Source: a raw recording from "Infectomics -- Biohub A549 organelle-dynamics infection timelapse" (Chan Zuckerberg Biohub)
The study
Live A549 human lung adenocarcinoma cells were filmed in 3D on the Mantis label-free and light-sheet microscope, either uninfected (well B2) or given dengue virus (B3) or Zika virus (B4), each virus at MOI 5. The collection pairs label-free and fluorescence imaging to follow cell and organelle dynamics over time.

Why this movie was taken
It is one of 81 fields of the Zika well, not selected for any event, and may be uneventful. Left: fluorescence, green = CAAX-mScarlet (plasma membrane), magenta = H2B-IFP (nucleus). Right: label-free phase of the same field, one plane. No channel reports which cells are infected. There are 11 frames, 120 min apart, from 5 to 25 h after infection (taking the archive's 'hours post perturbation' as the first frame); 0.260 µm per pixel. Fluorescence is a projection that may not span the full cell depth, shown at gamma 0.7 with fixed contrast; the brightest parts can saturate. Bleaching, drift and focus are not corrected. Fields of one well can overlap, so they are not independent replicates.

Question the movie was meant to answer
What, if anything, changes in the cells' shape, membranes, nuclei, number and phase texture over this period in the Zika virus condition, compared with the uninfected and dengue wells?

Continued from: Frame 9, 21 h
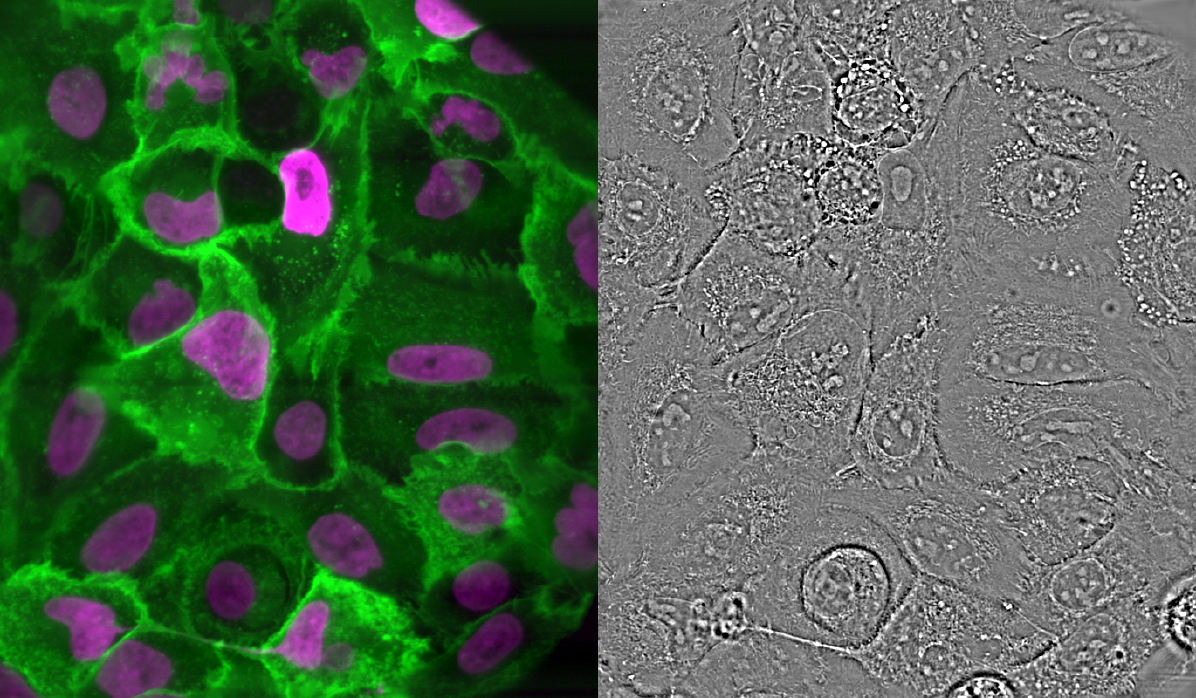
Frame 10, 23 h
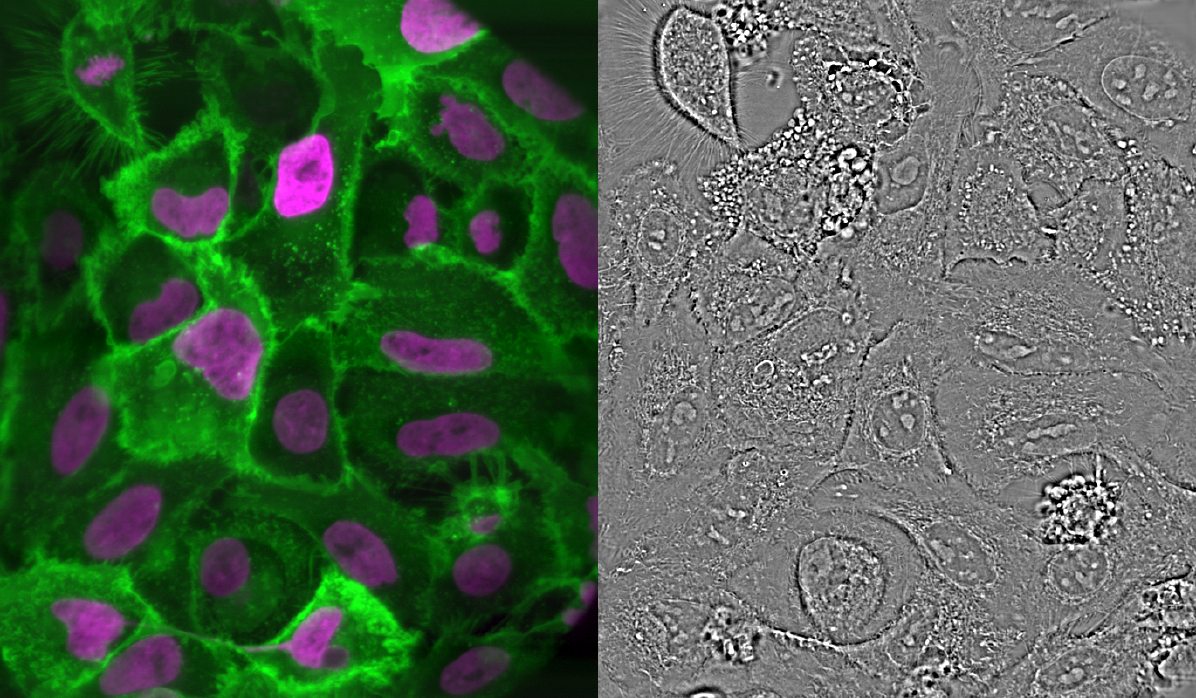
Division and death are now both visible in the sheet. At the upper left, a cell is in mitosis: its H2B has condensed into a ragged, metaphase-like plate, and its raised, lens-shaped body is anchored by radiating CAAX-positive retraction fibres. On the right, a granule-ringed cell has probably divided, since two small, indented nuclei replace its single one.

At the lower right, a CAAX-rich spread cell has collapsed into a blebbed, refractile clump with a shrunken H2B remnant, probably by apoptosis. Beside the strongly H2B-positive nucleus, the vesicle-ringed body has shrunk into a bleb-like cluster, and the nucleus has lost its hollow, supporting pressure over a viral cage. The upper vesicle-ringed cell looks flatter.

The fragmented-nucleus cell at the top is gone from its place, leaving debris and a gap; detachment or migration could explain this. So could one suspected 21 h daughter's disappearance, leaving that division unconfirmed. Late Zika toxicity is possible, but ordinary turnover remains so.

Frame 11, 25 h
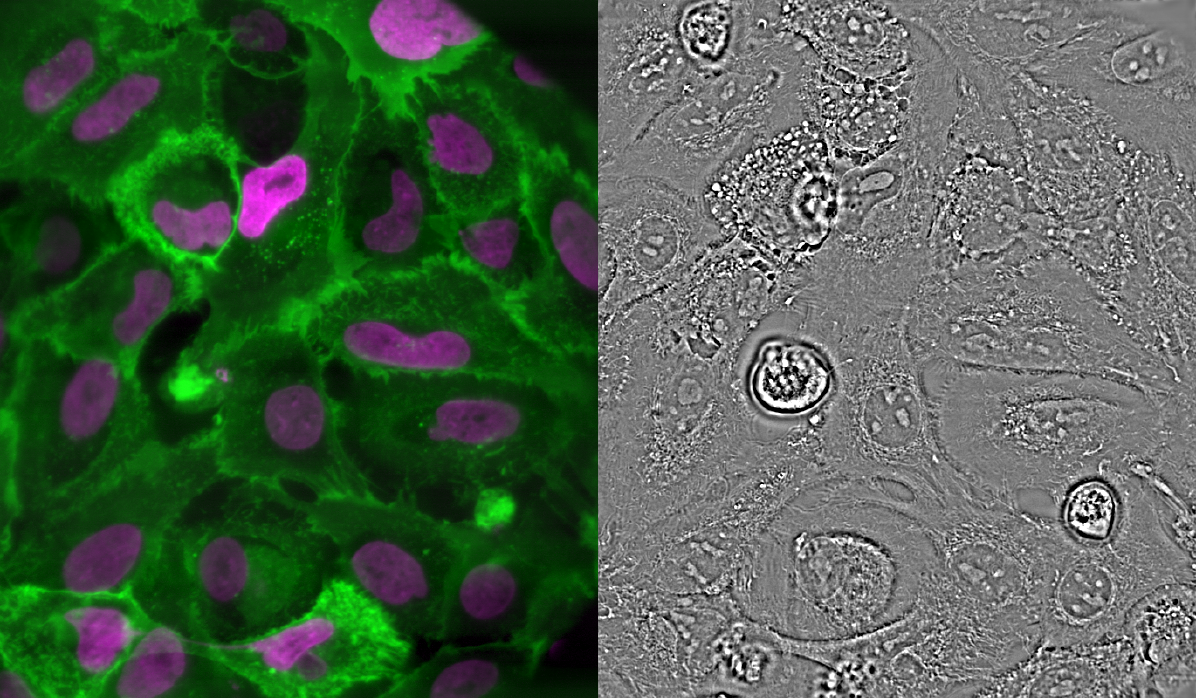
The large central cell, followed since 5 h, has probably died, while the upper-left mitosis has succeeded. The central cell's spread body and uncondensed triangular nucleus are replaced by a round, coarsely granular body in phase, with a dense CAAX clump, a tiny ring of H2B and an uncovered gap. Apoptosis with detachment fits best; rounding with the nucleus lifted out of the projection is possible, since two earlier spheres that lost their H2B probably divided, but the ring looks like a chromatin fragment.

At the upper left, two parallel oval nuclei in flat cells replace the metaphase plate. On the right, the two small nuclei have enlarged, supporting division there. The lower-right apoptotic clump has compacted and lost visible H2B. The bleb-like cluster beside the strongly H2B-positive nucleus has also shrunk to one refractile body, probably another death.

It lies against a cell packed with refractile vesicles, whose kidney-shaped nucleus curves around a CAAX-poor hollow. Zika vacuolation or other stress could explain this. Low in the field, the chromatin bridge still joins the sisters, 14 h after it first appeared. By 25 h, deaths remain scattered within a mostly intact, dividing sheet.

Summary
A549 cells spread on the substrate by actin-driven protrusion, detach to round up, divide and respread, so the sheet turns over while staying mostly continuous. From 5 to 17 h, the cells mainly migrated and exchanged places. A CAAX-rich cell low in the field divided by 9 h but segregated its chromosomes badly: a chromatin bridge joined the daughters from 11 h to the end. A second cell rounded at 9 h and probably divided by 11 h.

From 19 h, rounding and vesicle-filled cytoplasm became more conspicuous, with vesicle-ringed bodies beside the strongly H2B-positive nucleus by 21 h. At 23 h, one cell was in metaphase while another had collapsed into apoptotic-looking blebs. By 25 h, two parallel nuclei had replaced the metaphase plate, one vesicle-ringed body had shrunk to a refractile remnant, and the large central cell, followed with some uncertainty across 2-h gaps, had probably died.

Division and death therefore coexisted. Many nuclei stayed smooth with clear nucleoli, while others became notched, some where a neighbour or vesicles pressed on them.

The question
The movie shows a late change, but not that Zika caused it. Coarse, refractile phase texture grew from about 4% of this field at 5 h to 16% at 25 h. It also grew in three uninfected fields, but only from 3–5% to 5–8%; another Zika field went from 4% to 8%, and a dengue field from 2% to 12%, mostly in the last frame. Compact, blebbed bodies at 23–25 h were more frequent in the infected fields. So late rounding and death here exceed these few controls, are not unique to Zika, and come from one well per condition.

Other changes are less telling. Vesicle-packed cells, lobed nuclei, small H2B bodies and rounded cells also occur without virus, and a vesicle-packed cell was present here at 5 h. CAAX redistributed with ruffling, retraction and blebbing; its brightness fell by about 30%, more than in the uninfected fields, but bleaching and changes in which cells fill the field are uncorrected. Nuclear number has no steady trend after 7 h. Wild-type A549 cells infected with Zika at low dose kept their confluence for six days, protected by RIG-I (PMC7349056), so heavy killing by 25 h was not to be expected, although the dose here is higher.

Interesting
1. The chromatin bridge lasts at least 14 h, stretching to about 40 µm while one sister keeps a small H2B body, probably a micronucleus. The bridge itself is nearly certain, because H2B marks it at every time point from 11 h. Other human cells delay abscission for several hours around such bridges, which may then break under mechanical force (PMC8699595). Nothing links it to infection. Faster imaging, with midbody and lamin markers, would show whether the membranes ever part.

2. Large refractile vesicles accumulate in some cells, with scalloped nuclei nearby. They could be swollen ER, lysosomes or lipid droplets. The accumulation is fairly certain, its cause is not. Staining for viral envelope protein or dsRNA alongside ER, lysosomal and lipid markers would separate these.

3. A rimmed cell low in the field stays round from 19 h, then looks broader with an off-centre nucleus at 25 h. It may be inside a neighbour or merely pressed into it. Confidence is low; full-depth membrane imaging and ROCK inhibition would test entosis.

